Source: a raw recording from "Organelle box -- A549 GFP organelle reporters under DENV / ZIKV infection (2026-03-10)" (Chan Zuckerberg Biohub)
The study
Live A549 human lung adenocarcinoma cells, each well carrying one GFP-tagged organelle marker, are imaged in 3D every 6 h on a spinning-disk confocal in two uninfected wells, one Dengue-infected and one Zika-infected well. The collection allows one marker to be compared across conditions.

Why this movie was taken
It is one uninfected control field (well A1) among 32 control, 8 Dengue and 16 Zika fields with this marker. It was not chosen for what it shows and may be uneventful. Left: GFP-tagged NPM1, a nucleolus marker, as a maximum projection that may not span the cells' whole depth; gamma 0.7, fixed contrast, brightest parts can saturate. Right: label-free phase of the same field, one plane, reconstructed from brightfield. Only 4 frames, at 0, 6, 12 and 18 h after the first frame; cells can move, divide or detach unseen between them. 0.353 µm per pixel; fluorescence reduced in size. No added correction for bleaching, drift or focus. Fields of one well may overlap and are not independent replicates.

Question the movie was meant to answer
Without virus, what do the NPM1 signal, the nuclei and the cells look like over 18 h, and does anything change, as a baseline for the infected wells?

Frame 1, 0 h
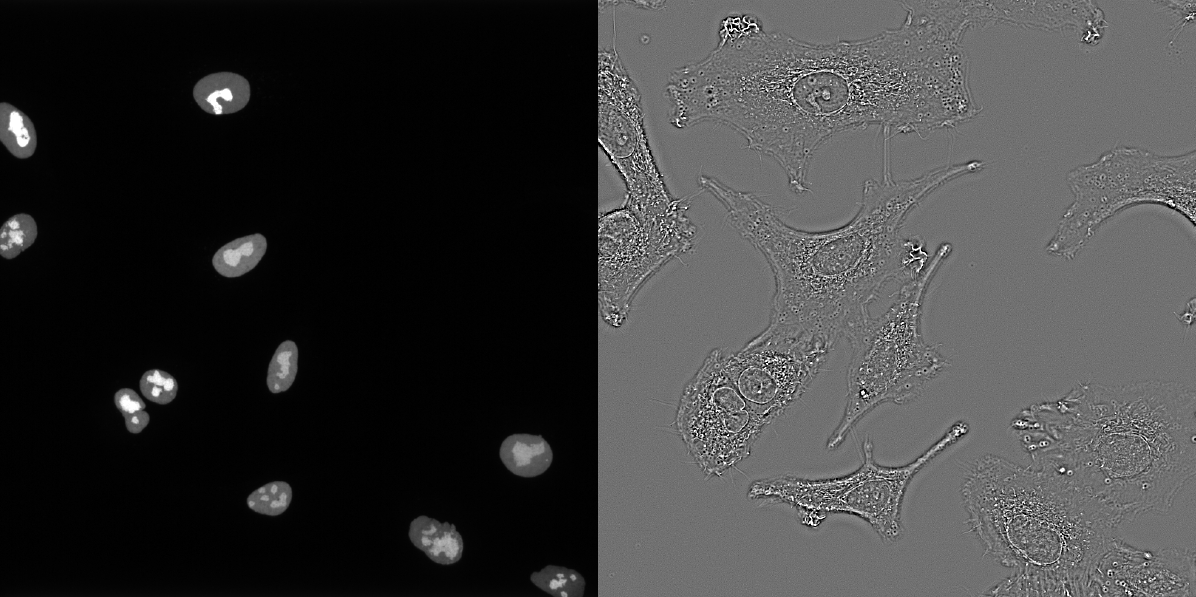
These A549 lung carcinoma cells are in interphase, with NPM1 concentrated in their nucleoli, where ribosomes are made. From other work, RNA polymerase I transcribes ribosomal RNA at the inner nucleolar compartments, and NPM1, a pentameric RNA-binding protein, helps form the surrounding liquid-like granular component, where pre-ribosomal subunits mature. NPM1 exchanges constantly with the nucleoplasm, and it disperses under nucleolar stress, such as Pol I block by actinomycin D (PMC5133708), or when nucleoli disassemble in mitosis. This uninfected well asks how far its distribution drifts without virus, the baseline for Dengue and Zika.

All 11 labelled nuclei hold bright NPM1 bodies over a dimmer nucleoplasmic pool, with the cytoplasm dark, so nucleoli are assembled and no cell is in open mitosis. Some nuclei carry one large lobed nucleolus, probably fused from smaller ones, while others keep several. A large nucleus on the sparse side, with a crumpled outline, has ragged NPM1 bodies with fine fragments, so texture already varies. Overall signal differs between cells, probably through reporter expression; saturation in the brightest nucleoli prevents comparing their NPM1 content.

Phase shows flat, attached cells with granular cytoplasm and long, narrow extensions, consistent with migration. Two adjacent nuclei match in area (about 127 µm² each) and nucleoplasmic NPM1, and each has granular cytoplasm on its outer side, so they are probably recent sister cells still pressed together; one binucleate cell cannot be excluded. One has a smaller attached lobe containing its own nucleolus; a past division error could explain this, so abnormal nuclear shape already exists without infection.

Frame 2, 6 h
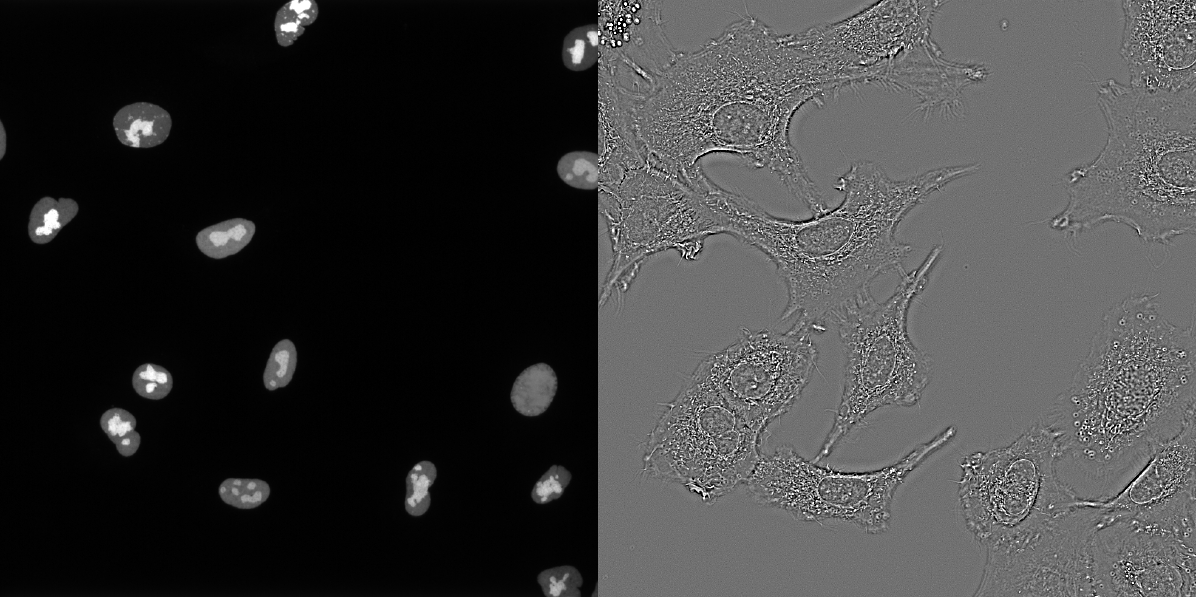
Two processes stand out against a stable background: one cell has probably divided, and another is probably entering mitosis. On the sparse side of the field, the large nucleus with ragged NPM1 bodies (221 µm²) is gone. Two smaller nuclei (155 and 113 µm²) with similar NPM1 levels lie near its place, with a taut process running between their cells, so they are probably its daughters; arrival of neighbours remains possible.

In the flat cell beside them, NPM1 is nearly uniform through an oval nucleus of unchanged size. This is probably the cell that had a broad nucleolus at 0 h, with similar round vesicles around the nucleus, so its granular component has dispersed. Phase now shows coarse mottling across this nucleus, which was smooth before, and the NPM1 is notched along its rim, as condensing chromosomes would do. Prophase therefore fits better than Pol I stress, although the cell is still flat and no DNA marker confirms it. In other work NPM1 leaves chromatin in earliest prophase, without nucleolar stress (PMC8823707). In the large upper nucleus, NPM1 forms fine nucleoplasmic foci and its main nucleolus is no longer saturated, perhaps a partial redistribution.

Elsewhere nucleoli keep their architecture: the two-lobed body, the elongated body with a small satellite and the three-body nucleus are recognisable. NPM1 molecules exchange quickly in other work, so such stable shapes suggest that rDNA and surrounding chromatin restrain the droplets. Phase shows cells migrating and making new contacts. The paired nuclei have moved apart with an apparent boundary between them, as expected of two cells; both have grown (to 141 and 160 µm²), and the attached lobe persists.

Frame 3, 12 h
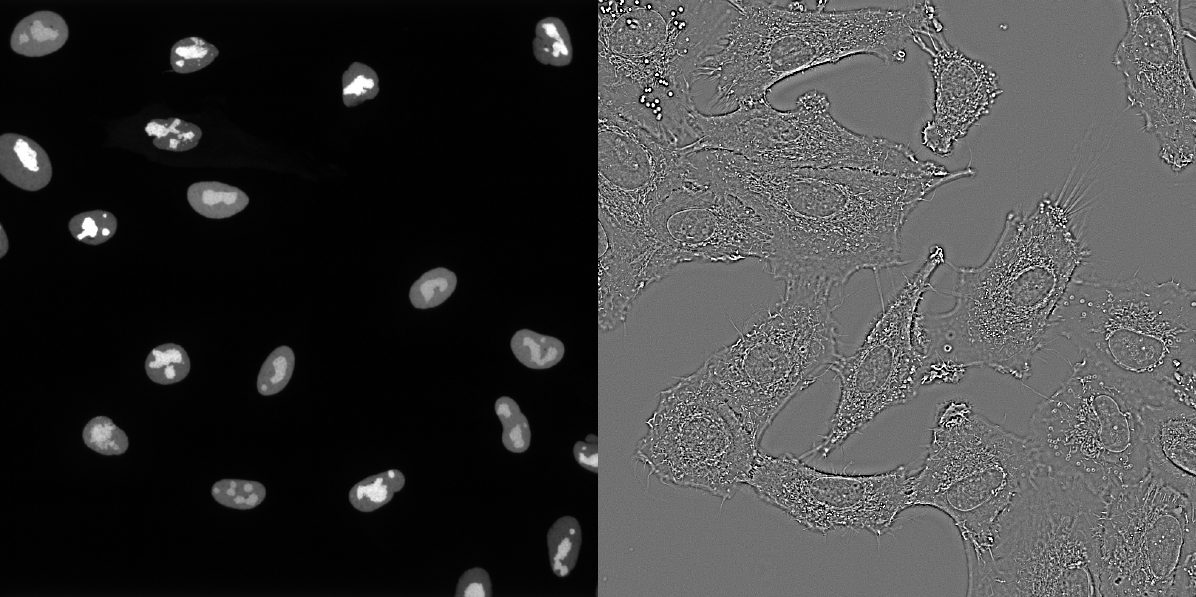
The culture is probably proliferating as well as moving. The cell with dispersed NPM1 at 6 h is no longer seen. Near its position lie two adjacent flat cells whose nuclei (198 and 168 µm²) have similar nucleoplasmic NPM1 and formed nucleoli, and both carry the round cytoplasmic vesicles seen in that cell. They are probably its daughters, which favours prophase over Pol I stress at 6 h, but division fell between frames; recovery plus a migrating neighbour remains possible. Labelled nuclei, including those cut by the edge, rise from about 16 to 20, through division, entry at the edges, or both.

The large upper nucleus with NPM1 foci (261 µm²) is also no longer recognisable. Two smaller nuclei nearby (159 and 175 µm²) have fragmented nucleoli with small NPM1 satellites, and one cell has faint NPM1 throughout its elongated cytoplasm. They may be the daughters of that cell. Similar faint cytoplasmic NPM1 appears beside fragmented nucleoli in paired nuclei in other uninfected fields, one of which caught a cell in late division, so incomplete re-import after mitosis is more likely than high expression.

The two-lobed and satellite-bearing nuclei keep their layout over 12 h, and the multi-nucleolar nucleus nearly does, though two of its bodies now touch. The three-body nucleus has grown to 181 µm² and its bodies have rougher outlines. In its neighbour with the attached lobe, NPM1 has a ragged, feathery border and less contrast with the nucleoplasm, and the lobe has become a shallow notch, so that lobe was not a fixed defect. Reorganisation before mitosis is one guess.

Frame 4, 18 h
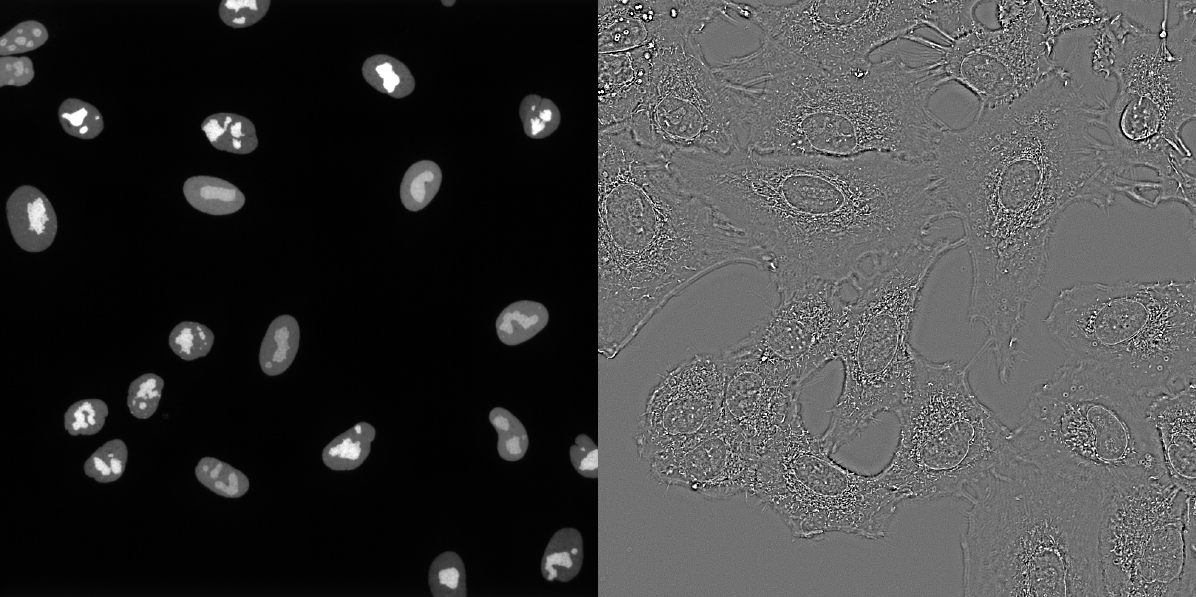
Three cells have probably divided in these 6 h. In the lower-left group two nuclei, the feathery one and its three-body neighbour (164 and 181 µm²), have given way to four slightly smaller ones (151–163 µm²) with closely matched nucleoplasmic NPM1, where phase shows smaller cells packed together. This supports my guess that the feathery border preceded mitosis, although mitosis was not imaged and neighbours may have moved in. The likely daughters have irregular nucleoli with small NPM1 satellites, as expected if nucleoli are still fusing after reassembly. At the upper-left corner, the large nucleus in the cell filled with refractile granules has given way to two adjacent nuclei of the same nucleoplasmic NPM1 level. Each has several rounded nucleoli, and the granules now lie around both, which makes inheritance from one mother likely.

The large nucleus at the left edge, now fully in view, is of about the same size as before, but its nucleolus has become ragged with fine foci around it, so it may be the next to divide. Nucleolar layout has shifted in some interphase cells. The two-lobed nucleolus has lost its waist and become a bar, and the separate bodies of the multi-nucleolar nucleus have become fewer and longer. The satellite-bearing nucleus keeps its layout while growing from 164 to 224 µm².

The fragmented nucleus keeps its pattern, but its cytoplasmic NPM1 has faded to the level around other nuclei. This favours late import over steady high expression, though cell spreading may also dilute the signal. As a baseline, uninfected cells grow, spread and probably divide (about 23 labelled nuclei), so ragged or briefly dispersed NPM1 alone would not indicate infection.

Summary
NPM1 helps form the granular component of nucleoli, where, from other work, pre-ribosomal subunits mature. It exchanges with the nucleoplasm and disperses when nucleoli disassemble in mitosis. At 0 h all 11 labelled A549 nuclei had assembled nucleoli. By 6 h one large, ragged nucleus had probably divided into two. A flat cell held nearly uniform NPM1 in a nucleus with coarsely mottled phase texture, probably prophase. By 12 h two nearby nuclei with formed nucleoli had probably replaced it. A large upper nucleus with NPM1 foci had perhaps given rise to two with fragmented nucleoli, and a lower-left nucleus had a feathery NPM1 border. By 18 h that nucleus and its three-body neighbour had given way to four slightly smaller nuclei, and a granule-filled cell at the upper-left corner to two, all probably daughters. Labelled nuclei rose from 11 to about 16, 20 and 23 through division, entry at the edges, or both. Cells moved, broadened and made new contacts, and several tracked nuclei enlarged.

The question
Without virus, NPM1 stays mainly nucleolar for 18 h, over a dimmer nucleoplasmic pool, and cells remain attached, spreading and probably dividing. All four frames show this, so the movie answers clearly for overall appearance. It answers only partly for change: dispersed NPM1 and fine foci (6 h), a feathery border and faint cytoplasmic NPM1 (12 h), and probable daughters in every interval occur without infection, but no rounded or separating mitotic cell was imaged and the 6 h gaps leave lineages uncertain. Saturation prevents comparing NPM1 content in the brightest nucleoli. This is one field of one well, with no infected comparison here, so it cannot set the frequency of these states or show what the viruses change.

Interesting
1. Joined nucleoli may relax and merge slowly. One nucleolus kept two lobes joined by a waist through 12 h and was a bar at 18 h, at nearly constant projected area; bodies in the multi-nucleolar nucleus also became fewer and longer. Simulations suggest that the chromatin network slows nucleolar coalescence (PMC8613291). Moderately sure, since a projection can hide gaps. Test with 3D imaging every few minutes and labelled rDNA.

2. NPM1 texture may change before division. The dispersed nucleus (6 h) and the feathery one (12 h) probably divided, the one with foci (6 h) may have, and the three-body nucleus was only slightly rougher at 12 h, so the change would be late or variable. In other work NPM1 leaves chromatin in earliest prophase without nucleolar stress (PMC8823707). Moderate confidence; stress is less likely but not excluded for the dispersed cell. Test with a DNA dye, a FUCCI reporter and fast imaging, plus low-dose actinomycin D as a stress reference.

3. One cell with fragmented nucleoli had cytoplasmic NPM1 at 12 h, no longer visible at 18 h. The same combination in paired nuclei of other uninfected fields suggests incomplete re-import after mitosis; transient overexpression is the alternative, and spreading may add dilution. Moderate confidence, since this field has only one such cell. Test by tracking cells from anaphase with a nuclear-import reporter and staining endogenous NPM1.

